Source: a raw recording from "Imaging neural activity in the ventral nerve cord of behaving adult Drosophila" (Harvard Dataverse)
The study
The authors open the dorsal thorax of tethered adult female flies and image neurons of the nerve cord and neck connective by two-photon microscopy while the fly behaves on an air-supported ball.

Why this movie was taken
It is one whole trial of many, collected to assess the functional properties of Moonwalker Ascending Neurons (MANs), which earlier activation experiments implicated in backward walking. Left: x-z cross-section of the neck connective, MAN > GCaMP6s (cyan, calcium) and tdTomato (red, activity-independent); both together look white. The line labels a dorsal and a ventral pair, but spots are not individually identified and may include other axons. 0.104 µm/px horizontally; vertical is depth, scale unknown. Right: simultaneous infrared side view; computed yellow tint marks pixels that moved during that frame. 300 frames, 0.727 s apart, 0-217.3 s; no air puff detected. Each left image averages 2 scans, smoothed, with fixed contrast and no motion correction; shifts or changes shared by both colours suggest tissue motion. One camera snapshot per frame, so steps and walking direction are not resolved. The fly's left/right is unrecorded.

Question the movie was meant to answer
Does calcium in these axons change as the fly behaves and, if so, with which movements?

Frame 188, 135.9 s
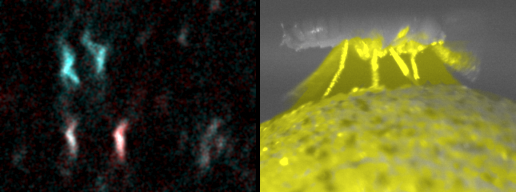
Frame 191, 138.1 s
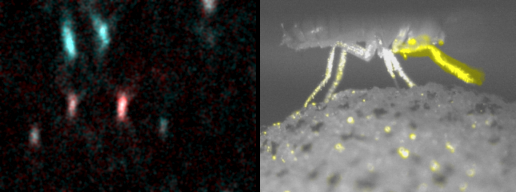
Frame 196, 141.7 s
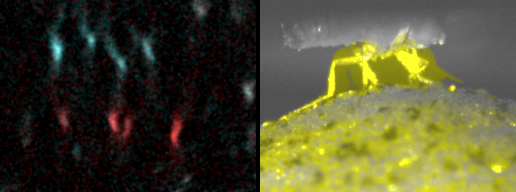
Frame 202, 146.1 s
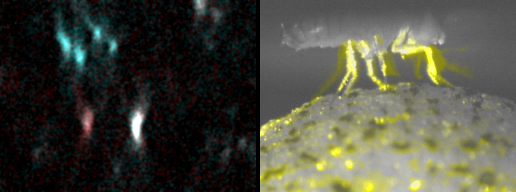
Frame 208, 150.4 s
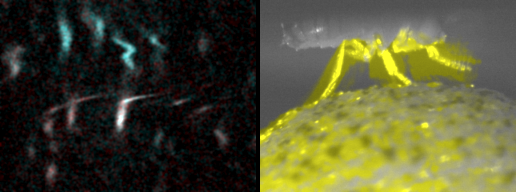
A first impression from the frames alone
A large one-sided calcium event reverses the middle pair's usual balance. Seen: the axon that is tdTomato-dominated for most of the trial gains GCaMP6s from 143.9 s, becomes the brightest spot at 146.1 s, is GCaMP6s-richer at 148.3-149.0 s and fades by about 155 s. Its partner, bent identically by the same neck motion, stays tdTomato-dominated. This is the clearest such event in the trial, and the upper axons show no matching change. Inference: each middle axon carries a partly separate signal, perhaps turning, load or posture on one side. A rare spontaneous burst is also possible.

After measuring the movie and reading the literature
One axon of a matched pair rises alone
In one fly, the two axons of a mirror-image pair in the neck often show calcium rises one at a time, although a second pair in the same images rises and falls almost in unison.

What drives these signals could not be tested: the movie does not give turning direction or leg kinematics, the axons are not individually identified, and only one animal shows the pair.

What is seen is clear within that limit. The neck connective shows two mirrored pairs of axons. The upper pair behaves as the source paper describes for dorsal Moonwalker ascending neurons: its left-right correlation is 0.98, against 0.96 in the paper. The middle pair, measured identically, gives 0.29, at the edge of a shuffled null, although each axon is highly reproducible between halves of its pixels (0.94). Of its rises, 14 of 25 came without a comparable change in the partner; for the upper pair it was 0 of 19. A second trial of the same fly gives 0.39 against 0.98, and 11 of 19 against 1 of 27. Two other flies show no comparable second pair.

The flagged event is real but less pure than described. From frame 195 to 199 both middle axons rise. From frame 201 the right one continues alone, peaks at 1.37 at frame 205 and is back to 0.61 at frame 214, while its partner averages 0.69, near its own median. Because of the shared start, my detector does not count it as a solo rise. The reversal is not unique either: another occurs at frames 284-289, and the left axon has larger ratios of its own.

Could processing have made it? Each image averages two scans, so one axon can appear twice. In frames without overlapping copies the correlations barely change (0.26 and 0.40). Clipped pixels were excluded, red did not rise with green, and the spacing of the two axons stayed constant. Raw values were not available.

Several measurements limit the claim. In the second trial the correlation exceeds chance, and reaches 0.55 when the ball is still, so the two axons are partly, not fully, separate. The left-right difference follows horizontal position in this trial (-0.39) but not in the other (-0.03). Only 5 of 25 solo rises were detected while the ball was still, so I do not claim that they precede walking.

That the middle pair is the line's ventral pair is inferred from depth and symmetry. The source paper names that pair and leaves it aside in the text I read. The nearest known result, PMC10076225, already reports ascending pairs that are active asynchronously, so this is a new case of a known kind. Regressing the middle pair's difference on recorded ball yaw, in every fly with a visible ventral pair, would decide the cause.

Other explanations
1. Tissue motion or focus: the two axons' red co-varies (0.77), but right red does not rise with green, and the log ratio difference is unrelated to red balance (0.01; 0.07 in 1629). About 3%. Against my reading: the difference does correlate with horizontal position here (-0.39), though not in 1629 (-0.03).
2. Saturation, gamma or display scaling: reversal survives exclusion of clipped pixels; raw values not available. About 2%.
3. Swapped spots, or copies superposed by averaging two scans: spacing is constant, and the result holds in frames without overlapping copies (0.26 and 0.40). About 2%.
4. Spontaneous activity unrelated to behaviour: cannot be excluded; not rare. About 30%.
5. The middle axons are not the ventral MANs, or are two unlike axons that look mirrored: not excluded. About 30%.
6. Dissection damage or unequal expression: could explain a standing offset, but not solo rises on both sides. About 7% as a main cause.

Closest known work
Nearest: PMC10076225 (opened, selected passages). A screen of ascending neurons that includes the MAN line; turn ANs (SS51046) are asynchronously active and eye-groom ANs (SS25469) sometimes so, while broadly tuned walk ANs are synchronous. Same: a bilateral pair of ascending axons not active together. Differs: other lines; the passages read do not mention the ventral MAN pair; extended data not viewed.
PMC6197219 (opened): same line and dataset; dorsal MANs synchronous (0.96), DNa01 less so (0.53) and linked to turning; the ventral pair is not analysed.
PMC12279373, PMC12778575 (not opened): descending neurons that predict steering.
Left as new: only that a second pair in this line, probably the ventral MANs, shows partly separate left and right signals, in one fly.

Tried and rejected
Tested and rejected as the cause: saturation, spot exchange, overlapping scan copies, shared motion, measurement noise. The log ratio difference relates weakly to ball motion (-0.16 here, -0.24 in 1629). Lag search: peak at lag 0, 0.29 and 0.39. The claim that activity begins before walking was narrowed: frames 285-286 here show the right axon up alone with the ball still, but only 5 of the 25 solo rises (2 of 14 here, 3 of 11 in 1629) were detected while the ball was still. Front legs sometimes move while the ball is still, so this is not rest. Turning direction could not be attempted. Seven of ten searches used.

